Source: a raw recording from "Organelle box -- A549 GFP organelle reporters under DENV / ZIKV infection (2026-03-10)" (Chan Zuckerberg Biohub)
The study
Live A549 human lung adenocarcinoma cells, each well carrying one GFP-tagged organelle marker, were imaged in 3D every 6 h on a spinning-disk confocal in Dengue-infected, Zika-infected and two uninfected control wells.

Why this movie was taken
It is one of 16 Zika fields with this marker, all from well D1; there are also 8 Dengue fields (C1) and 32 control fields (A1, B1). The collection allows organelle appearance to be compared across conditions and time; this field was not chosen for what it shows. Left: GFP-tagged NPM1, a nucleolus marker, as a maximum projection that may not span the whole cell depth (gamma 0.7, fixed contrast; brightest parts can saturate). Right: label-free phase, one plane, reconstructed from brightfield. Four frames, at 0, 6, 12 and 18 h after the first; filming began a few hours after virus was added, exact delay and dose not given. 0.353 µm per pixel, each panel about 211 µm wide. No channel reports which cells are infected. Cells can move, divide or detach unseen between frames. Bleaching, drift and focus are uncorrected; fields of one well may overlap and are not independent replicates.

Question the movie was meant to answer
In a Zika-exposed well, do the NPM1-GFP pattern, cell shape or cell number change over 18 h, and if so, how?

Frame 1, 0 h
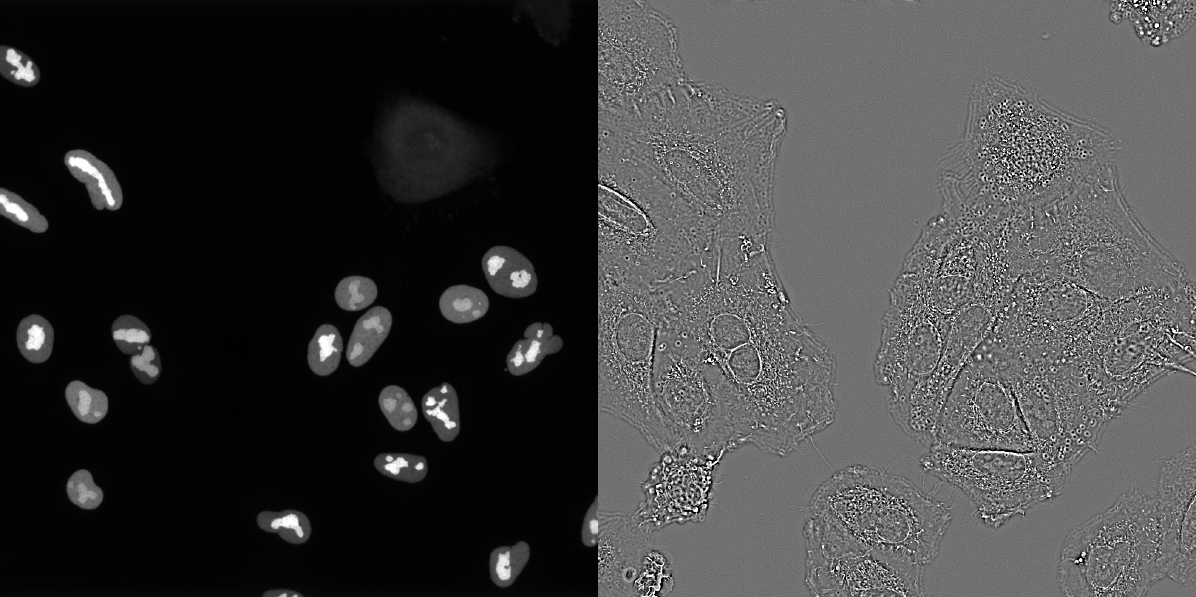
These A549 epithelial cells build ribosomes in their nucleoli, where NPM1 pentamers help form the outer granular component, the site of late subunit assembly. Work elsewhere shows that NPM1 is held there by multivalent binding to rRNA and arginine-rich proteins [PMC4786410], yet exchanges with the nucleoplasm. Blocking rRNA synthesis or other nucleolar stress can round up nucleoli or release NPM1. Zika replicates on ER membranes, but its capsid protein can enter nucleoli, and in infected neural progenitors nucleolar NPM1 fell [PMC5709411], so the experiment asks whether exposure changes this compartment or the cells around it.

At this first time point most nucleoli look intact: NPM1 forms irregular, lobed bodies, sometimes several per nucleus, over a weaker nucleoplasmic pool. The cells differ, however. Some concentrate NPM1 at least four- to sevenfold over the nucleoplasm, while neighbours with brighter nucleoplasm reach only about twofold. That could reflect expression differences, cell state or early stress; infection cannot be assigned. One nucleus is multilobed.

A granular cell at the tip of the larger island is probably in mitosis: NPM1 fills its whole cytoplasm, leaving a dimmer centre with a few fine specks, as expected once the envelope has opened and some NPM1 coats the chromosomes. Its total signal is within the range of interphase nuclei, so it has dispersed NPM1 rather than lacking it.

Most cells are flat and adherent in islands with free space around them. A compact cell beside the left island keeps a nucleus with nucleoli, so it is probably alive and poorly spread. A blebbing cell at the field corner shows only faint diffuse NPM1 and may be mitotic or dying, and a small NPM1-free clump is probably a cell remnant.

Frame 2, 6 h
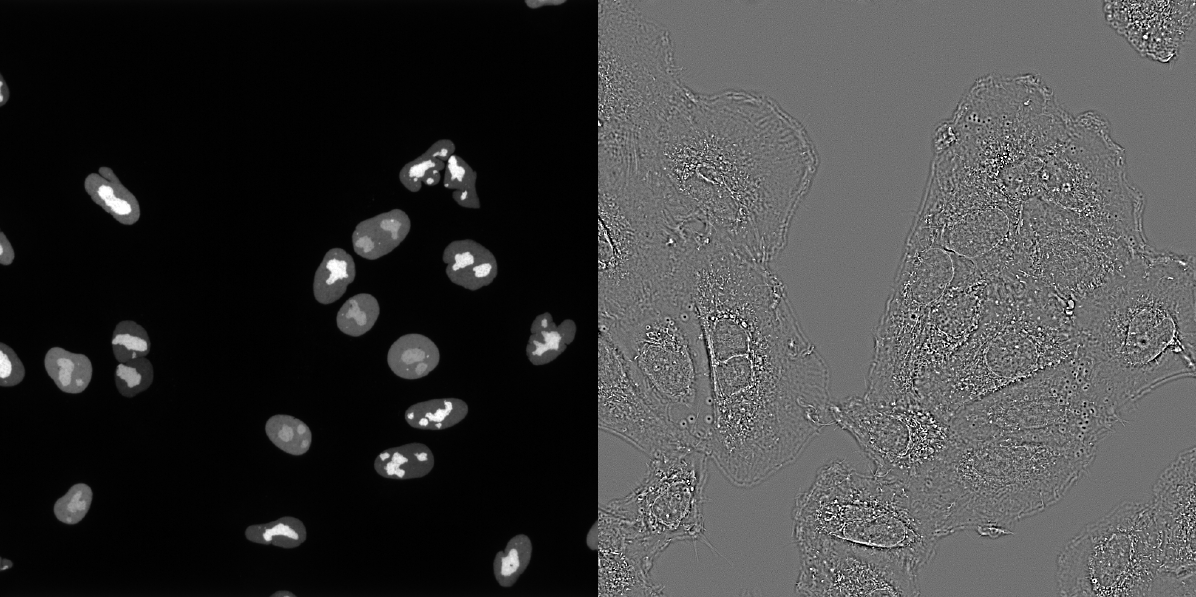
A cell has probably completed mitosis and rebuilt its nucleoli. At the tip of the larger island, where the cell with dispersed NPM1 lay, two adjacent NPM1-positive nuclei now sit over a cleared cytoplasm, while the neighbouring nuclei can all still be matched. NPM1 is known to disperse when the nuclear envelope breaks down and to return as rRNA transcription resumes. Both new nuclei are lobed, suggesting imperfect chromosome segregation or envelope reassembly; whether cytokinesis finished is unclear. The blebbing cell at the corner has also lost its diffuse signal, and an NPM1-positive nucleus now shows at the field edge, so it may have left mitosis too, although most of it lies out of view.

The other nuclei keep irregular nucleoli, with no general rounding or NPM1 release. Strong and weak partitioners keep their differences while changing places, favouring a stable cell trait such as tag expression over rapidly progressing stress. The islands also remodel their edges.

The compact cell beside the left island has flattened and keeps its nucleoli, so it is alive. No widespread cell loss is evident.

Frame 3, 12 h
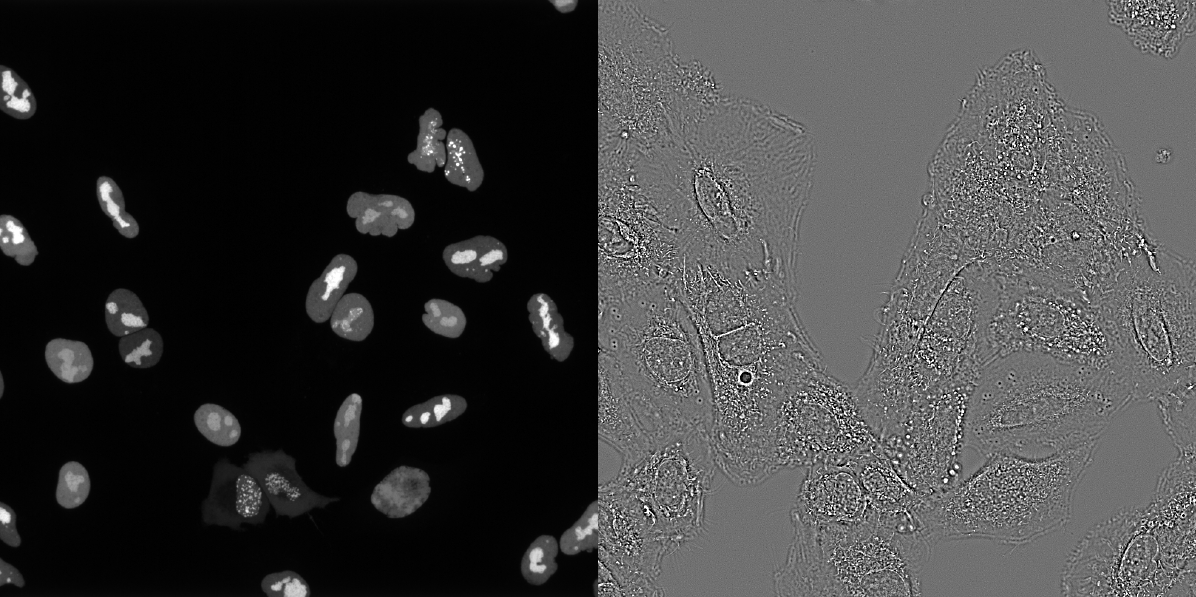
A cell has divided and its two daughters are rebuilding their nucleoli. In the gap between the islands, adjacent cells carry NPM1 both diffusely in the cytoplasm and in many small nuclear foci, as in telophase to early G1, when NPM1 known to disperse in mitosis returns through prenucleolar bodies. The mother was probably the strongly labelled cell that lay close by at 6 h and can no longer be found.

A second cell has probably divided too. The larger island held four weakly partitioning nuclei and now holds five; one rounded nucleus of about 230 µm² has given way to two smaller ones, about 160 and 185 µm², with matching nucleoplasmic NPM1 and formed nucleoli, in cells that both carry bright perinuclear vesicles. Nearby, a still-spread cell has a mottled, rough-edged nucleus without distinct nucleoli. Its total NPM1 is close to that at 6 h, so the protein has spread through the nucleus rather than been lost, perhaps on entering prophase, although release under stress is possible.

The two nuclei at the tip of the larger island behave differently: their large nucleoli have given way to scattered small foci over brighter nucleoplasm. Their joint change suggests a shared cytoplasm or cell-cycle state, or nucleolar stress; infection cannot be assigned. Another nucleus has become deeply lobed but keeps its nucleoli, and a neighbour's nucleolus looks more granular.

Most other nuclei retain irregular nucleoli, and no widespread loss is evident, so remodelling remains cell-specific.

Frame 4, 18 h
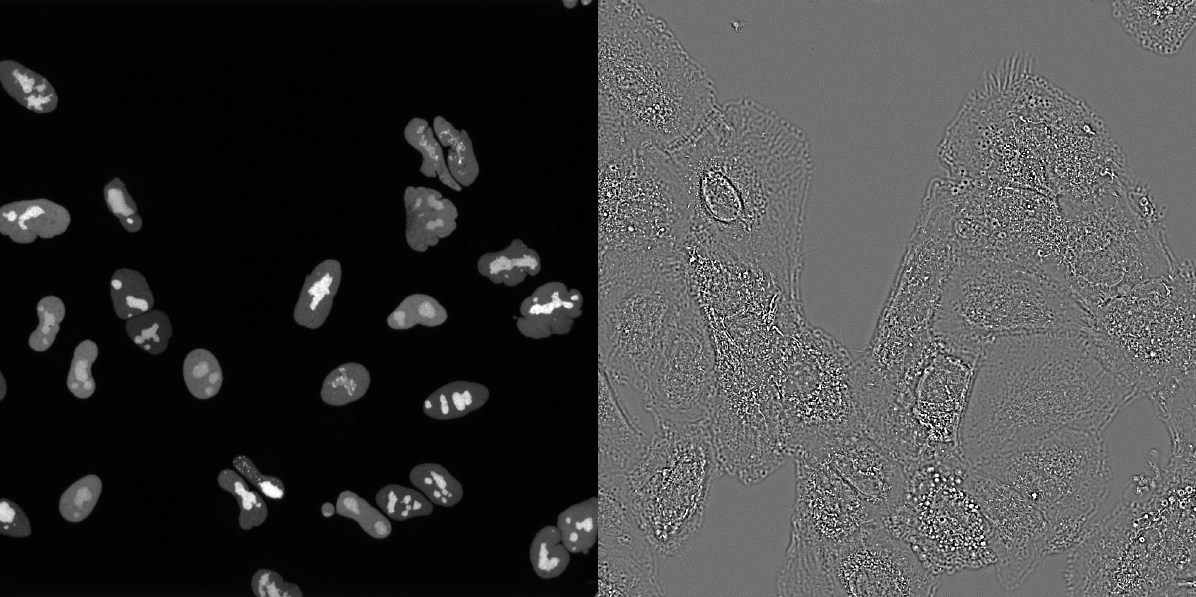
The dividing cells have finished rebuilding their nucleoli. The pair in the gap between the islands has cleared NPM1 from its cytoplasm and gathered it into large nucleoli, although one elongated daughter still holds scattered foci. The mottled nucleus has been replaced by two adjacent, similar nuclei with several nucleoli each, supporting prophase over stress. In the left island, one nucleus of about 210 µm² has probably also become two of about 160 µm². Cells in this exposed well can therefore still divide and assemble nucleoli, whether or not these ones are infected.

Other changes persist. The paired nuclei at the larger island's tip keep fine, scattered NPM1 and are now elongated, and the cell with the granular nucleolus probably now has it split into small pieces, possibly through altered rRNA transcription. A nucleus notched at 12 h is now more deeply lobed, and the one multilobed from the start still is; both keep nucleoli. Several recent daughters are also indented or dumbbell-shaped, so incomplete rounding-out after mitosis may explain part of the lobing. Flaviviruses rearrange the cytoskeleton through a nuclear-membrane linker [PMC10766649], but whether that bends these nuclei is a guess, and aneuploidy or crowding could do it too.

The vesicle-rich cell, probably one of the daughters in the larger island, has an NPM1-positive body about 5 µm wide beside its nucleus, probably a micronucleus. None was separate from its nucleus at 12 h, so it may have budded off since; in HeLa cells buds can form in interphase as well as from chromatin bridges [PMC2851613].

Widespread loss or NPM1 release is absent.

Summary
A549 cells concentrate NPM1 in the granular component of nucleoli, where ribosomal subunits mature. They disperse it in mitosis and gather it again in the daughters. At 0 h one cell, probably mitotic, held NPM1 throughout its cytoplasm; by 6 h two lobed nuclei with nucleoli occupied its place. At 12 h a pair of cells held many nuclear foci and residual cytoplasmic NPM1, and a weakly partitioning cell in the larger island had probably also divided. By 18 h the pair had cleared the cytoplasm and formed large nucleoli, though one cell kept scattered foci. A mottled nucleus at 12 h was probably replaced by two by 18 h, and one left-island nucleus probably also divided.

Most interphase nuclei kept irregular nucleoli and a stable degree of NPM1 partitioning. The lobed pair instead lost its large nucleoli by 12 h and had not recovered them at 18 h. The islands meanwhile spread and joined.

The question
This movie answers partly. It describes the changes but cannot attribute them to Zika. NPM1 changed in individual cells, through mitotic dispersal and reassembly (in every interval) and through fragmentation in the tip pair and probably one other nucleus (12–18 h). General rounding or release is not seen: median nucleolar over nucleoplasmic NPM1 was at least 5.1, 5.7, 3.9 and 4.8 at the four times, without a steady fall, and four uninfected fields ranged from 2.8 to 5.7. In infected neural progenitors, by contrast, this contrast fell by about 40% [PMC5709411]. Cells moved and closed gaps, and more nuclei were indented by 18 h, about 7 of 22 measured, many of them recent daughters. The four uninfected fields gave 5 of 17, 2 of 18 and two zeros, so lobing here is within the span of controls, though at its upper end. Visible nuclei, counting the early mitotic cell, rose from roughly 22 to 29 or 30, through probable divisions and entry at the field edges; unseen losses remain possible. Infection is unmarked, and fields of one well are not independent replicates.

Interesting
1. The tip pair shares its nucleolar change from 6 to 18 h and its irregular shape. It may be one binucleate cell left by failed cytokinesis, with altered rRNA transcription; I am moderately confident of the shared state, less so of its cause. A lobed nucleus in a second Zika field also held finely broken NPM1 at 12 and 18 h, and I saw none so fine in interphase nuclei of the four uninfected fields, but two fields cannot establish a virus effect. Membrane and DNA labels, nascent-RNA labelling and viral staining would test this.

2. Two touching nuclei in the left island stay together in all four frames, apparently within one cytoplasm from the start. This suggests a stable binucleate cell that existed before filming. Touching pairs and multilobed nuclei are also present in uninfected fields from the first frame, so division errors are probably part of this line's baseline. I am fairly confident; a membrane marker and counts across wells would test it.

3. A vesicle-rich cell at 18 h has an NPM1-positive body beside its nucleus, probably a micronucleus that was not separate at 12 h. Similar small bodies lie beside nuclei in uninfected fields, so it needs no viral cause. Zika is known to cause ER-derived vacuolation in other cells [PMC6971992], but the vesicles could be lipid droplets or endosomes, and were already bright in this cell and its probable sister at 12 h. DNA and lamin labels would test the body; lipid, ER and viral-antigen stains would test the vesicles.

